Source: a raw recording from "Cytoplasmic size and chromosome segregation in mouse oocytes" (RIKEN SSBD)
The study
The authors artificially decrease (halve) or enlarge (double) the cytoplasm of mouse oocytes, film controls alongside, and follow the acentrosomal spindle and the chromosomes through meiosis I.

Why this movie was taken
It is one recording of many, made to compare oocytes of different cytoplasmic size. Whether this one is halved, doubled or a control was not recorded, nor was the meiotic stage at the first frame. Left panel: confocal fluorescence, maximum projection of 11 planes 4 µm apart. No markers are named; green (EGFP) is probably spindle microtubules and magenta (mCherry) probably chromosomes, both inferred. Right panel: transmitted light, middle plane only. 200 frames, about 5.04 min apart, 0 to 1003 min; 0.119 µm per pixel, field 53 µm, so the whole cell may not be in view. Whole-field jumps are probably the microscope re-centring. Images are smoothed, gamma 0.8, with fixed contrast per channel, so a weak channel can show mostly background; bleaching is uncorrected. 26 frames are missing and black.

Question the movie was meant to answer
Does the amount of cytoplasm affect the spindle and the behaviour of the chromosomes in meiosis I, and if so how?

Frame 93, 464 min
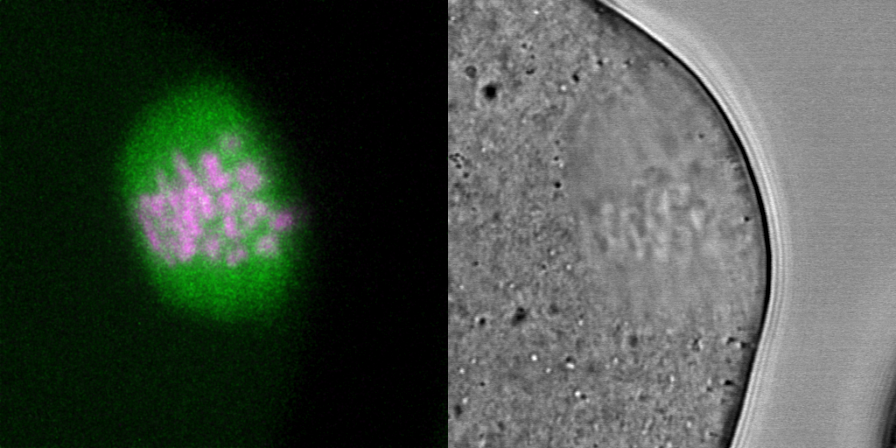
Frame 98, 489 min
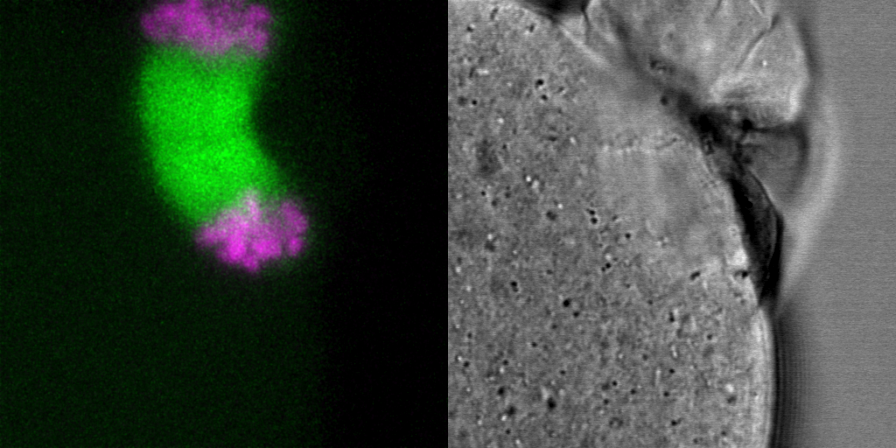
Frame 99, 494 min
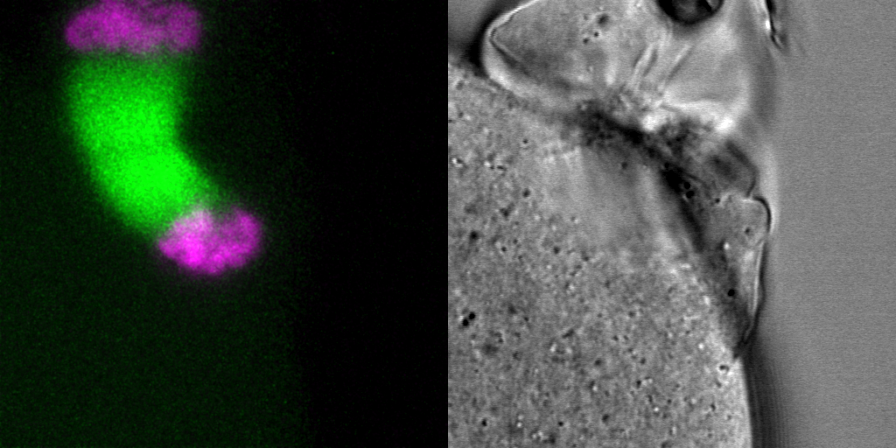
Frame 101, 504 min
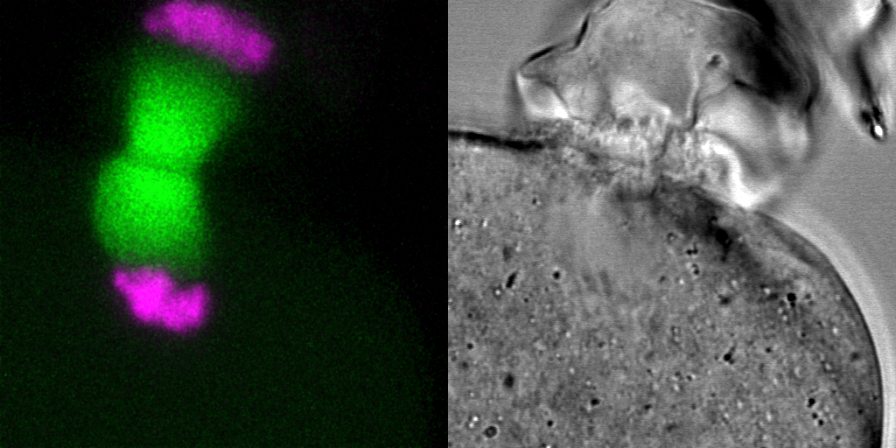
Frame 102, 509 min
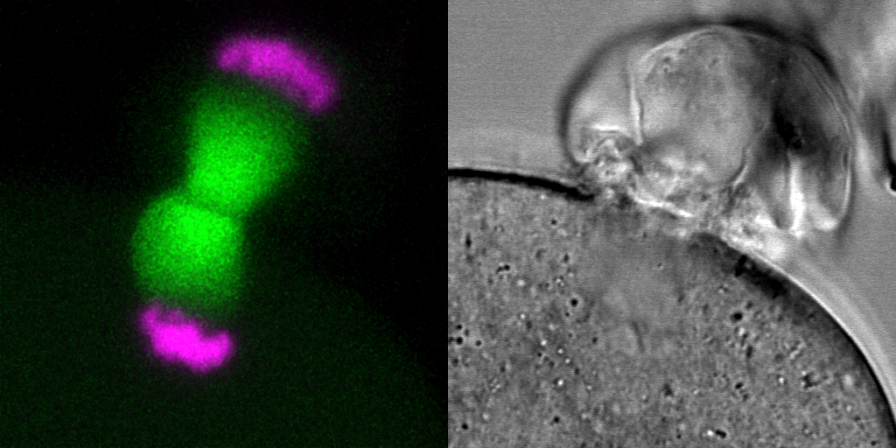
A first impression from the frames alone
Meiosis I divides in a meiosis II-like geometry: a cortex-parallel array, two competing bulges, then rotation. Seen: at anaphase I the array lies along the cortex rather than end-on. At 489-494 min it is bowed, with its concave side toward a cortical fold, and clear bulges sit beside both homolog sets. By 504-509 min one bulge has become the polar body, the other has merged into smooth cortex, and the array is straight and points outward. Established: mouse meiosis I spindles usually reach the cortex with one pole leading, whereas meiosis II spindles lie parallel and rotate during anaphase. Inference: each chromatin set may have induced its own cortical domain. Symmetry between the two domains would then break, one would win, and the array would be turned by furrowing and cortical flow. A large shared spindle that cannot approach end-on may default to this mode. Cell rotation or a passing bleb beside the retained set could explain part of it.

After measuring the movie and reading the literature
Two bulges form; one becomes the polar body
In two of three mouse eggs filmed through the first meiotic division, the dividing spindle lay along the cell edge and a bulge rose beside each chromosome set; one bulge then flattened while the other became the polar body, a course already known from the second division.

Three needed tests could not be run: the spindle's angle in 3D (only projections exist), cortical actin or myosin, and comparison by treatment (unrecorded). A fourth, whole-cell rotation by granule tracking, failed.

Mouse eggs shed half their chromosomes twice. In meiosis I the spindle usually meets the cortex pole-first; in meiosis II it lies along the cortex and a bulge rises over each chromatid set before one is lost. The first reader saw a meiosis I division resembling the second kind, and the pixels agree.

In the main movie the metaphase spindle lies within about 5° of the cortex tangent. Two frames are missing at anaphase onset. At frame 98 the array is bowed around a cortical fold, with a lobe at the upper homolog set and a smaller bulge beside the lower. That bulge grows to frame 100, then merges into smooth cortex. The sets' distances to the cytoplasmic outline go from 10.0 and 10.8 µm (frame 99) to 4.6 and 18.3 µm (frame 104); the upper set is clipped until 101.

A second oocyte repeats it without the gap: two large lobes flank a midzone fold at frames 87-92, and one is gone at 93. Depths go from 6.8 and 7.0 µm to 15.4 and 4.8. A third starts near-parallel and ends pointing outward but is never bowed, and its second lobe is ambiguous. So paired bulges are seen in 2 of 3 oocytes. The fourth movie shows no anaphase in frames viewed.

Against a choice made after anaphase begins, the winning set was already about 2 µm nearer at the start in the second and third oocytes. The green outline does not resolve the fold, which rests on single-plane transmitted light. Projection could hide a moderate tilt; it could not make two lobes in that plane.

Unbending and changing relative depth exclude rigid rotation as sole cause, though in the second oocyte the array's image direction barely changes. The idea that a large shared spindle forces this mode is not supported: the second oocyte has one nucleus.

The best explanation, inferred, is the mechanism known in meiosis II: two protrusions, a one-sided furrow, and collapse over the internalised set. Whether chromatin or spindle pushing makes the bulges is open; in meiosis I, chromosomes alone did not sustain them.

Wei et al. already report non-perpendicular meiosis I spindles with near-side furrowing that become asymmetric when one pole anchors, and cite an earlier parallel spindle that rotates. What remains is paired bulges with one lost in anaphase I, not found in passages read. The source abstract is silent; its full text was unavailable. This is a new case of a known kind.

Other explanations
1. Rigid whole-cell rotation or re-centring explains the straightening. Against: relative depths change and the array unbends. For: in other2 chord direction barely changes (52-62° over frames 87-96) while the cortex changes around it. The needed test, granule registration, was run and was uninformative (0.11-0.18). Sole cause 5%; contributor about 50%.
2. The second bulge is an unrelated passing bleb. Against: it adjoins the retained set, grows over three frames in main, and is larger in other2. About 10% for main. other3's small bleb may be of this kind.
3. Bulges arise passively from one-sided furrowing plus spindle-pole pushing, without chromatin signalling. Consistent with PMC6168559; 35-40%.
4. Projection artefact: the spindle was tilted in z and looked parallel. Spindle 25-27 µm long in plane before anaphase in main and other2 and both other2 lobes in one transmitted-light plane make a steep tilt unlikely; a moderate tilt is possible. About 10%, higher for other3, whose pre-anaphase spindle is only 15-20 µm in projection and 23 µm at frame 126.
5. Manipulation of the oocytes (fusion, injection) favours soft, large bulges. Untestable: treatments unrecorded. About 30% as a contributor.

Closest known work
Nearest: PMC6168559 (opened), Wei et al. 2018, mouse MI. Same: a minority of anaphase I spindles are non-perpendicular, furrow early on the near side only, and (n=13, Fig. 8f) divide asymmetrically once one pole anchors and migrates; cites Elbaz 2010 (ECT2) for a parallel MI spindle that rotates 90°. Differs: protrusion is described as restricted to the leading pole; the passages read do not describe paired bulges with loss of one in MI.
PMC8448345 (opened), 2021, MII. Same course: parallel spindle, a protrusion over each chromatid set, furrow between, rotation, collapse of the protrusion over the internalised set, with mechanism. Differs: meiosis II.
PMC3690527 (opened), 2013: Cdc42-GTP in two cortical protrusions in anaphase II, and N-WASP in both before becoming restricted to the one forming the polar body; in MI a cap over one homolog set, and first polar body emission without functional Cdc42.
PMC3179692 (opened), Wang 2011: cap protrusion and unilateral furrow in MII.
PMC7341875 (opened): migration analysis used only spindles keeping the same orientation, so rotating cases would be left out.
Not opened: Elbaz 2010 (not in search results), which may already show the MI case. Left as new: paired bulges with loss of one in anaphase I, in 2 oocytes.

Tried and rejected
Whole-cell rotation by granule registration: peak correlations 0.11-0.18 with rival angles equally good, even in quiet frames; uninformative. Post-bulging circle-fit angles: rejected, low inlier fractions. Distance to the green outline replaced them but is in-plane, does not resolve the fold and is clipped in main 98-101. Pre-anaphase two-cluster splits divide the plate and were not used as an axis. Dependence on a large shared spindle: rejected on the single-nucleus repeat. A decision made after anaphase onset: not supported, since the nearer set already won in other2 and other3. Not runnable here: 3D angle from the z-stacks, actin or myosin imaging, faster sampling, comparison by treatment.

